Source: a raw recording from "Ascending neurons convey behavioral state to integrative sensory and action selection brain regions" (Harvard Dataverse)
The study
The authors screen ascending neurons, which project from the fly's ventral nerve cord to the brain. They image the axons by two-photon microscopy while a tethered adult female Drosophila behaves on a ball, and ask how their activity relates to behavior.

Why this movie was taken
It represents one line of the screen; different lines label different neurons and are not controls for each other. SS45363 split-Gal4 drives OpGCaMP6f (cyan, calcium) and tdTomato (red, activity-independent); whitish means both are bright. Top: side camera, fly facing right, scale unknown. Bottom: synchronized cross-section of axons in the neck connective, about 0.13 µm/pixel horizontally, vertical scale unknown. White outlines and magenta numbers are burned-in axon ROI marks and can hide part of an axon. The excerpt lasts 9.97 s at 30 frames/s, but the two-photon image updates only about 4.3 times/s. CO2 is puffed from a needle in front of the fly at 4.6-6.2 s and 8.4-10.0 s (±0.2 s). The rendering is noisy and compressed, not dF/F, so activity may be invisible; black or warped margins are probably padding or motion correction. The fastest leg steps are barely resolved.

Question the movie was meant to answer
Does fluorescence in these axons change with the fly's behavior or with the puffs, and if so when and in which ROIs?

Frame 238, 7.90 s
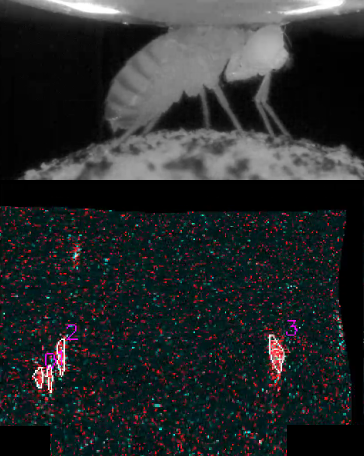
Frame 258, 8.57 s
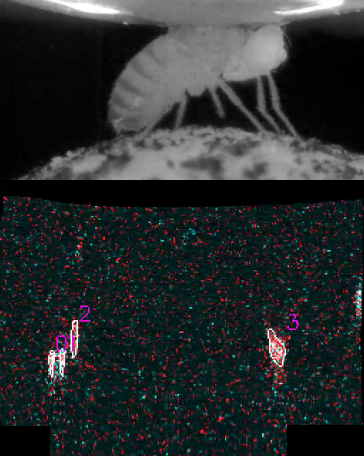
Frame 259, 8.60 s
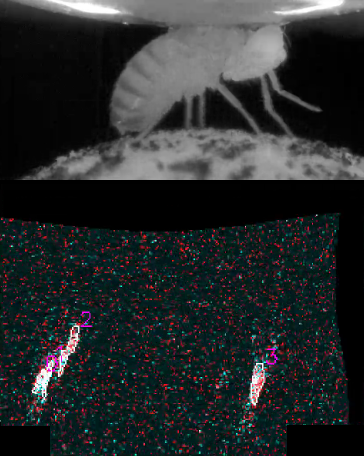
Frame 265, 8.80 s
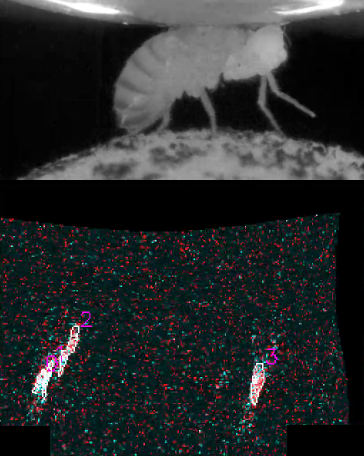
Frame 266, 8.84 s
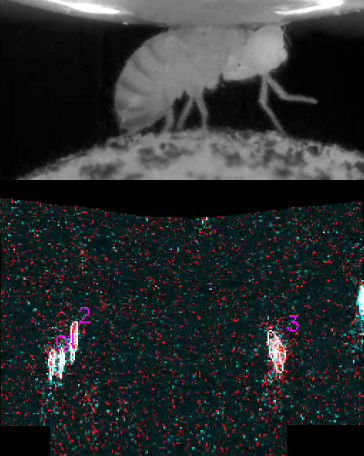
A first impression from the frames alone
Axon calcium rises while the fly is still standing, before the second retreat. Seen: ROIs 0 and presumed 1 gain OpGCaMP6f in the image first shown at 8.37 s (frame 252). Legs and ball stay still to about 8.47 s, and the backward push starts at 8.50 s. At the first puff a weaker gain, shown at 4.40 s, also precedes the reversal at 4.53 s, although that fly was walking. Inference: at least part of the signal is not feedback from backward stepping. It could report CO2 or airflow, arousal, or a copy of a retreat command. The first gain lies within the uncertainty of puff onset.

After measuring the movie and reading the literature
Early axon signal: the order is unresolved
At both of two air puffs in one fly, nerve-fibre spots brighten in a picture first shown 0.1 second before the puff visibly hits the antennae and just before the fly backs away, but each picture stays on screen for about a quarter second, so this excerpt cannot show that the signal came before the movement.

First, the limit: the claim needs the acquisition time of the axon rows relative to puff contact and leg movement. Raw scan times are not available, and no second movie of this line was offered. The claim is therefore untested, in one fly with two puffs.

What is seen: ROIs 0/1, measured together, gain calcium signal in the image first shown at 4.40 s and in the one first shown at 8.37 s, 2 of 2 puffs. An outline-neutral measure goes from about -34 (SD 8) to about -7 and rises further in the next image. The gain survives nine mask settings. A jump as large occurs once without a puff, from a similar level to -17, and ROI 2 or 3 rises weakly once each. The fly was not fully still: legs creep from about 8.1 s. Fast movement begins at 8.47-8.50 s.

The decisive addition is the antennae, which are blown back within one camera frame at 4.50 and 8.47 s. Both early images are first shown 0.10 s before that. Taken literally, the axons respond before the stimulus touches the fly.

I think it more likely (about 60%) that images are shown from the start of their scan. Each is held 0.233 s, and the authors align to 'the onset of each pulse'. ROIs 0/1 would then have been scanned near 4.55 and 8.52 s, just after contact and first movement. The lead would come from slow scanning and holding in the composite video, not from biology.

That convention is not established. Three of three usable images with motion only in their own window changed more than quiet ones, one only slightly, and head-band regression leans the same way. Against it, other regressions are broad or inconsistent, image 252 itself shows no tissue shift, image 210 and another movie suggest delay, and the puff line SS36112 brightens only 0.3 s or more after its antennae move. Processing could also contribute: registration, compression and authors' contrast limit amplitude, though they would not easily align with both puffs.

Cause is untested. Contact and stepping are one or two camera frames apart and an image spans seven, so airflow or CO2 sensing, arousal, feedback and command copy cannot be separated.

The nearest paper opened is the source itself, which reports puff-responsive ascending neurons in SS36112; its text does not name SS45363. DNx01 descending axons also respond to antennal puffs. What remains new is small: a better puff time for this excerpt and a warning against reading onset order from it.

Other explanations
Timing rival (shown after acquisition, about 40%): image 252 would cover 8.13-8.37 s and image 133 4.17-4.40 s, so gain would precede both puff contact and retreat. It then needs one of: valve click or weak early gas flow below visible antennal deflection, anticipation, arousal, a command copy, a fixed synchronization offset, or chance fluctuation.
Causes of the gain, all untested and partly overlapping:
1. Sensory response to puff (airflow, CO2, antennal or leg deflection) or arousal: about 45%. Fits 2 of 2 puffs, from walking and near-standing.
2. Feedback from the retreat: about 25%. Movement starts 1-2 camera frames after contact; estimated scan time is 0.02-0.05 s after movement began, tight for GCaMP but not excluded.
3. Retreat-command copy or anticipation: about 10%. No specific evidence.
4. Noise, focus or registration effect: about 15%. Image 98 has an equal jump without a puff; but 2 of 2 puffs, later images rise further, masks agree.
5. Response to slow creep from 8.1 s: about 5%; cannot explain the first puff, when the fly walked.

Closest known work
Nearest: PMC10076225 (opened). SS36112 ascending neurons respond to CO2 and air puffs and do not encode backward walking. Same: ascending axons, puff, retreat, same pipeline. Differs: other line; here the sensory-versus-motor question is open. Left as new: only a puff-contact time from the antennae and a caution about image timing in one SS45363 excerpt.
PMC9605690 (passages opened): CO2 puffs to the antennae raise calcium in R65D11/DNx01 connective axons with head-grooming and foreleg-rubbing trials removed. Differs: descending neurons.
PMC6197219 (passages opened): the connective imaging method, moonwalker ascending neurons, air puffs sometimes used. Differs: other lines; onset order not looked up.
PMC10274802 (abstract only): ascending flight-state circuit and predictive motor signalling.

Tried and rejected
Interior cyan by filling outlines failed: saturated axon merges with white outlines; replaced by C-R. First lag script crashed. Posture-versus-tissue regression in 5 movies: broad, inconsistent peaks, undecided. Motion-onset events conflict. Discordant-window test: only 3 usable images plus one 'previous only' case (main 217, 0.58) that is uninterpretable because it returns from a displaced image. 'Single' and 'median' images gave practically the same values, so the 18 mask lines are 9 settings. Automatic puff-contact search failed in SS36112 and R36G04 because forelegs cross the region; SS36112 read by eye.

